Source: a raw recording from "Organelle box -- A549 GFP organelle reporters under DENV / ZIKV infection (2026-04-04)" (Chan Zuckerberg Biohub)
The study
Live A549 human lung adenocarcinoma cells, each well carrying one GFP-tagged organelle marker, were imaged in 3D every 6 h on a spinning-disk confocal in uninfected, Dengue-virus-infected and Zika-virus-infected wells. For this marker there is one well per condition.

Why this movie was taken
It is one of 9 uninfected control fields (well A1), to compare with 8 Dengue (A2) and 8 Zika (A3) fields; it was not chosen for what it shows. No virus was added. Left panel: GFP-tagged LAMP1, a lysosome marker, in grey, as a maximum projection that may not span the cells' whole depth; gamma 0.7, fixed contrast, brightest parts can saturate. Right panel: label-free phase of the same field, one plane, reconstructed from brightfield. No nuclear or membrane channel is shown. 0.352 µm per pixel. Five frames, at 0, 6, 12, 18 and 24 h after the first frame; filming began a few hours after virus was added to the infected wells. Cells can move, divide or detach unseen between frames. Bleaching, drift and focus are uncorrected. Fields of one well may overlap and are not independent replicates.

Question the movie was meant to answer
Without virus, do the LAMP1 signal, its distribution, and the cells' number and shape change over 24 h, and if so how?

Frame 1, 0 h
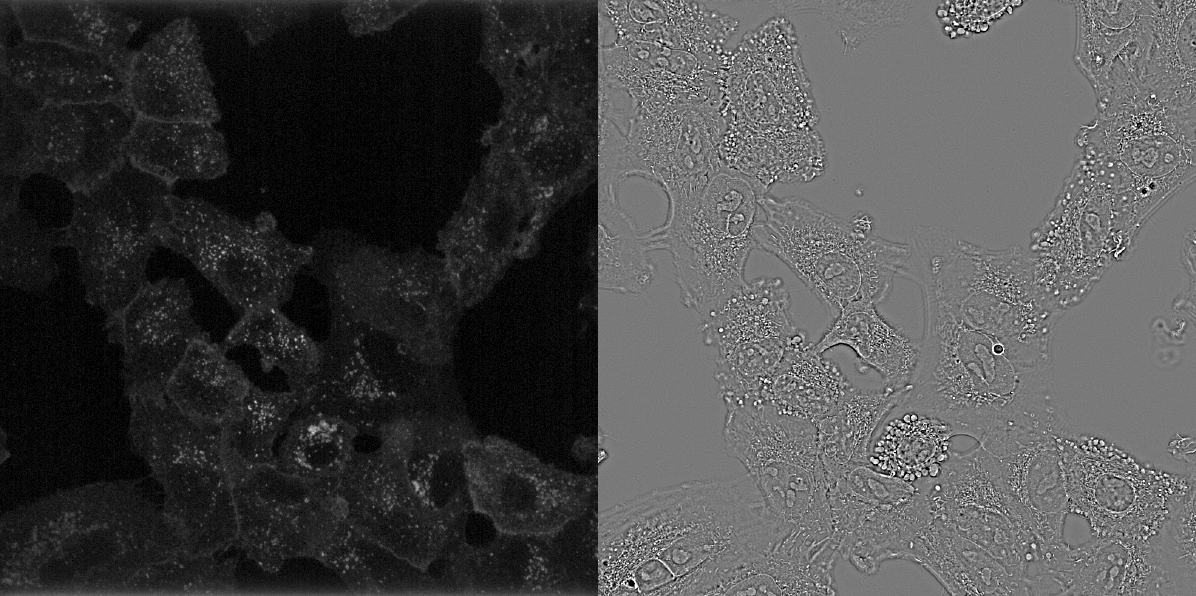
These A549 cells are lung epithelial cells growing as a loose, incomplete sheet, and their lysosomes carry GFP-tagged LAMP1. LAMP1 is a heavily glycosylated protein of the late endosome and lysosome membrane. From other work, it is made in the ER, passes through the Golgi and reaches lysosomes directly or, for much of it, by way of the plasma membrane [PMC13193097], while motors carry lysosomes along microtubules between the cell centre and the edge. Dengue and Zika enter through acidifying endosomes, so this virus-free well shows how much the compartment and the cells change from growth, crowding and imaging alone.

At the start, most cells are spread and attached, with about a third of the field left bare to grow into. Their lysosomes are small separate puncta, often grouped beside the dark nucleus but also scattered outward. LAMP1 also faintly outlines some cell borders, which probably means a surface pool, perhaps raised by tagging. A few compartments in the strand of cells bordering the large gap are rings, consistent with swollen endolysosomes whose membrane alone carries LAMP1.

The cells are not uniform. One compact cell is covered in bleb-like spheres and holds bright, clumped LAMP1 around a dark centre. Its nuclear outline and nucleoli are still visible, so it is not in mitosis; it may be stressed, poorly spread or in early death. A second sphere-covered cell sits across the largest gap, and several attached neighbours have vesicle-studded margins, so such features already occur without virus.

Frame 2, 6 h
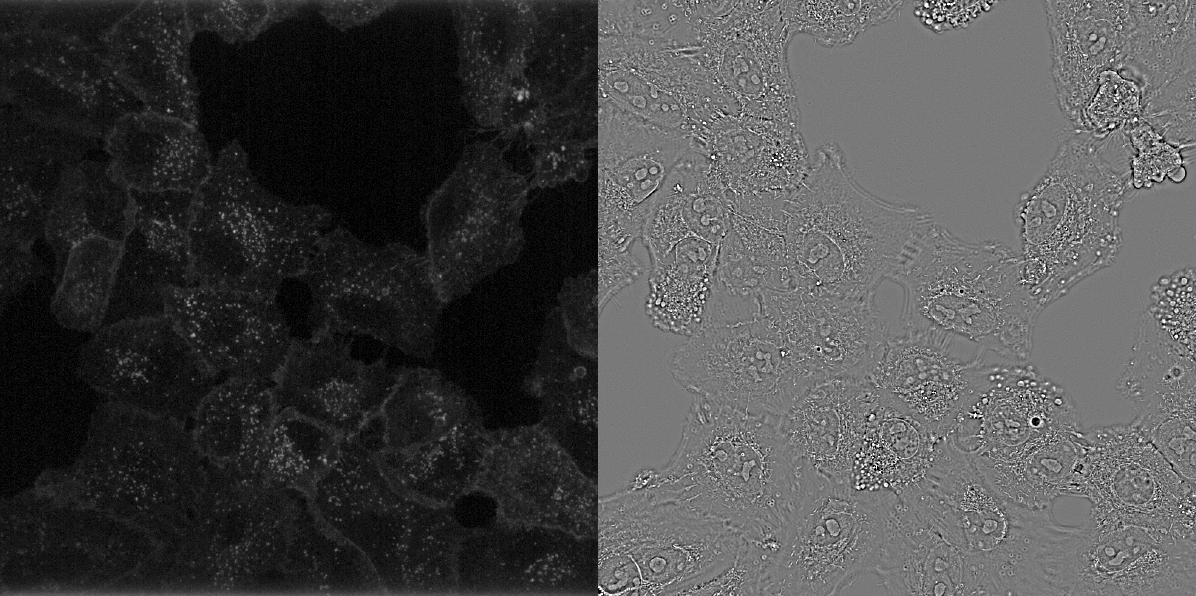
The A549 sheet is rearranging as its cells spread and move into bare space. Bare ground falls from about a third to under a quarter of the field; the slits between central cells have shrunk, probably through actin-driven protrusion and new contacts. The large gaps remain, and the strand beside one has loosened, so cells are moving rather than simply filling space. Vesicle-studded margins come and go: some cells beside the largest gap have smoothed, while one beside the side gap now carries a studded end.

LAMP1 still marks separate puncta, clustered beside the nucleus in some cells and scattered in others, with faint borders and an occasional ring. Their grouping has hardly changed, but the brighter puncta are somewhat dimmer, by about a seventh, without a loss of sharpness; bleaching or a thinner share of LAMP1 per cell could explain that.

Where the compact, bleb-covered cell lay, a spread cell now holds dense LAMP1 beside an intact nucleus, with spheres left on one flank. It is probably the same cell flattening out, which makes death unlikely, though six hours hides the link. Two compact, rough-surfaced cells now sit at the far end of the strand, both with bright LAMP1 clumps and held by thin tethers; they could be stressed, dying or recently divided.

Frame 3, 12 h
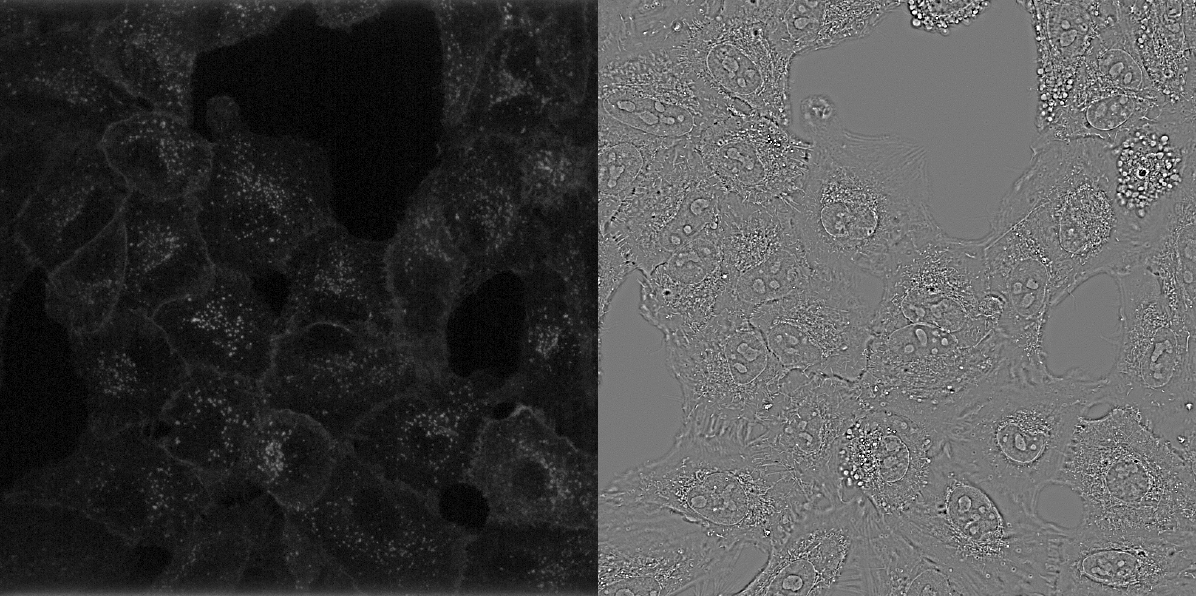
The A549 sheet is closing around its gaps, and bare ground is down to about 15% of the field. The channel beside the strand is now an oval hole enclosed by thin, spread margins, and the slits between central cells have mostly sealed. The largest gap has narrowed from two sides: the strand has moved in, and a central cell has pushed out a broad, LAMP1-poor lamella. Protrusion and migration probably drive this. Cells are also being added: about 33 nuclei can be counted, against about 28 at the start, through division or arrival, though no mitosis is caught.

LAMP1 remains in separate puncta, and the brightest continue to dim modestly. Tight clusters beside the nucleus are clear in several cells, but others stay scattered, so crowding has not imposed one arrangement. The rings in the strand are no longer evident, through lysosome remodelling or cell movement.

The two compact cells are gone from their earlier positions. Close to where one lay is a pair of flat nuclei with LAMP1 gathered between them, which could be recent daughters or one binucleate cell. Near the other is a bleb-covered cell with bright, clumped LAMP1. Respreading is possible for at least one, but their identities are uncertain. Several cells elsewhere still carry vesicle-studded margins.

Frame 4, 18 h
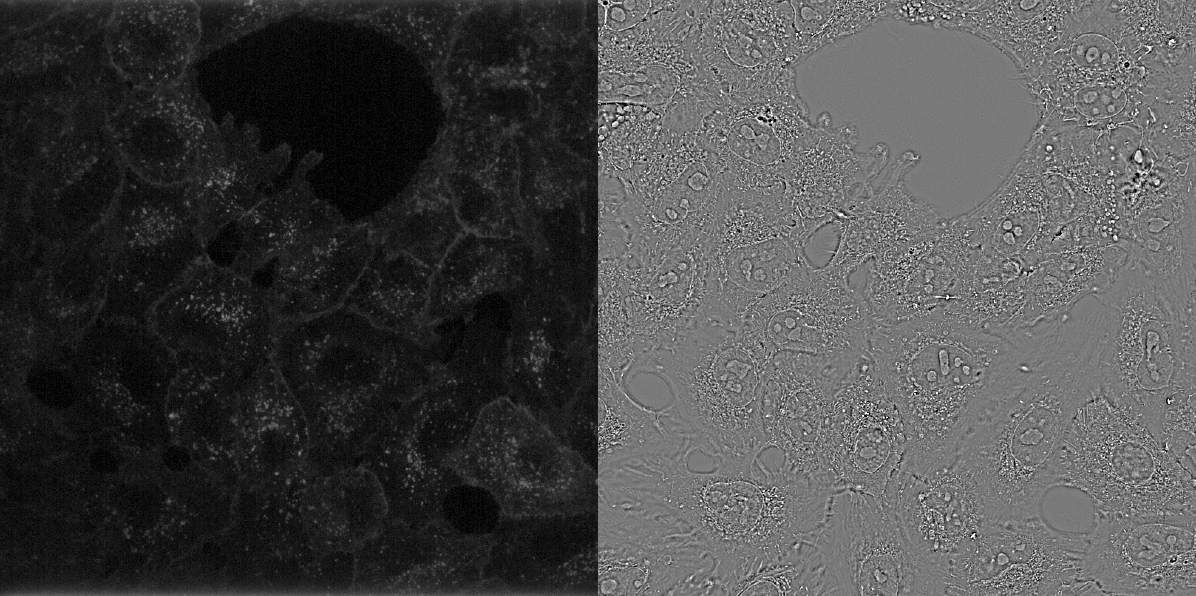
The A549 sheet is now close to confluent, with about a tenth of the field bare. Cells have nearly closed the side gap, leaving a small round hole, and a thin, LAMP1-poor lamella extends across most of the former oval hole. The largest gap, by contrast, has hardly shrunk. Most of its edge is smooth and curved, but where the broad lamella had reached at 12 h, ground is bare again and finger-like lobes remain. This suggests that the lamella partly retracted and left lobes attached, although the lobes may also be new protrusions. Rounded holes elsewhere suggest tension along their edges, perhaps from an actomyosin cable. One in the lower sheet has kept widening, to about 210 µm² from 60 at the start, and small new ones have opened, so cells still pull apart locally.

LAMP1 traces several borders in the strand more sharply, probably because neighbouring membranes now meet side by side; more surface LAMP1 is possible. Lysosomes remain separate puncta, slightly dimmer again, clustered in some cells and scattered in others, without an obvious shared shift.

Fewer cells have vesicle-studded margins. Where the bleb-covered cell lay, an irregular cluster of dense bodies remains with only moderate LAMP1 puncta around it. That fits fragmentation after death, but the cell could also have flattened or moved away.

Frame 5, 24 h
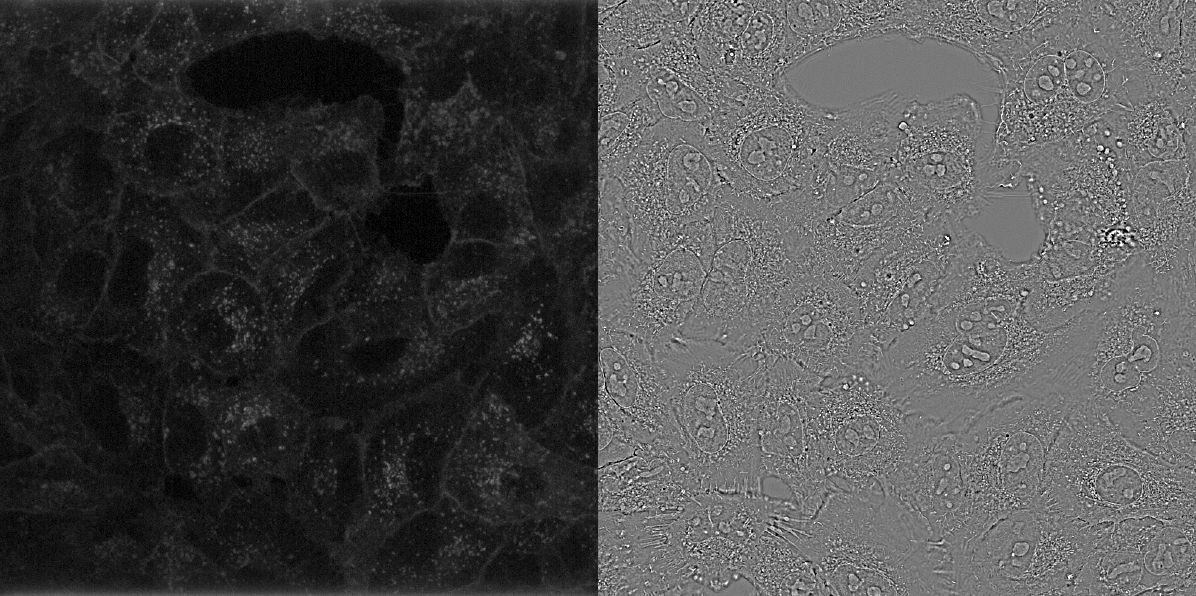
The A549 sheet keeps closing by moving cells into its largest gap, which has lost more than half its area since 18 h. Cells have crossed the formerly lobed margin and now front the gap with broad edges, so this sector is protruding again. A thin crescent remains, joined by a slit to a rounded opening that lies where cells sat at 18 h. It may be a new separation, or the tip of the old gap cut off and displaced as cells moved. Fine straight strands span it, probably tethers left as neighbours separated. Most smaller round holes have sealed, including the one that had been widening in the lower sheet, though small openings remain below.

LAMP1 puncta stay separate and keep a similar degree of grouping, but the brighter ones are now about a third dimmer than at the start. Total LAMP1 over the field has not fallen, so a similar amount is shared among more cells and a larger covered area; softer focus and bleaching could add to the dimming. One cell at the front holds puncta on the gap side of its nucleus, perhaps reflecting migration polarity. LAMP1 outlines many junctions, in line with closer packing.

A compact mass of dense bodies lies near the earlier cluster and now coincides with a bright LAMP1 patch. It could be debris taken up into a neighbour's lysosomes, or granular cytoplasm of a surviving cell. Two closely paired nuclei resemble the pair seen nearby at 12 and 18 h, which favours one long-lasting binucleate cell or old sisters over a fresh division. About 40 nuclei are now visible, and covered area per nucleus is about what it was at 0 h, so added cells account for much of the closure.

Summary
A549 lung epithelial cells multiply or arrive, spread and migrate until neighbours meet, while their lysosomes, marked by LAMP1, are probably moved continually by motors along microtubules. At 0 h the cells form a loose sheet with about 32% of the field bare, and several have vesicle-studded margins. Bare ground falls to about 23, 15, 10 and 5% at 6, 12, 18 and 24 h. By 12 h thin margins enclose the channel beside the strand as an oval hole, and by 18 h a lamella covers most of it. Closure is not steady everywhere: between 12 and 18 h the largest gap hardly shrinks and part of its edge pulls back, leaving lobes, before cells advance across it by 24 h, when a separate opening lies beside the crescent. Counted by eye, nuclei rise from about 28 to 33 to about 40, but no mitosis was caught. LAMP1 stays in separate puncta throughout, clustered beside the nucleus in some cells and scattered in others, but the brighter puncta dim by about a third. It outlines junctions more widely at 18 and 24 h, probably because membranes meet there. The compact, bleb-covered cell at 0 h probably flattened in place by 6 h; the fates of two compact cells at 6 h are uncertain.

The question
Mostly answered for this field. Without virus, bare area falls about sevenfold and visible nuclei rise by roughly 40%. Because covered area per nucleus is about the same at 0 and 24 h, added cells explain much of the closure; division, immigration and losses cannot be separated without tracking. Vesicle-studded margins become fewer, mainly after 12 h. LAMP1 changes in strength more than in place: clustering of the brighter puncta shifts by less than a tenth, whereas a simulated inward or outward shift of about a fifth would have been plain. The brightest puncta become about 35% dimmer and mean LAMP1 per covered area about 17% lower, yet total LAMP1 over the field does not fall. Sharing a similar total among more cells would fit; bleaching, softer focus and projection depth may contribute. Two other uninfected fields of this well dim similarly, while a third does not, so the trend is not universal. This is one well, and it cannot show what infected cells do.

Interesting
1. Vesicle- or bleb-studded cells are common at 0 h, still several at 12 h and scarce by 24 h. At one site a bleb-covered cell was followed by a flattening, nucleated cell, suggesting recovery; elsewhere dense bodies suggest possible death. In another uninfected field of the well a studded cell persists through 24 h, so the decline is not general. Imaging every few minutes with annexin V and a caspase reporter would separate recovery from death; this matters because blebbing could be mistaken for viral damage.

2. The largest gap has a mostly smooth, curved edge at 18 h with one sector partly withdrawn into lobes, yet that sector has advanced by 24 h. In other epithelia, cells crawl at convex edges and use purse-string tension at concave ones [PMC12527913]. The advance is clear and the earlier withdrawal likely; the mechanism is a guess. Live actin and myosin reporters, with Arp2/3 or myosin II inhibition, would test it.

3. LAMP1 outlines cell borders from 0 h, and more of them later, while puncta dim. This could be a surface pool raised by tagging, a shift of LAMP1 toward the surface, or simply adjoining membranes. I am moderately sure of the borders and unsure of the source. Surface LAMP1 antibody staining without permeabilisation, in tagged and untagged cells at matched densities, would distinguish these.

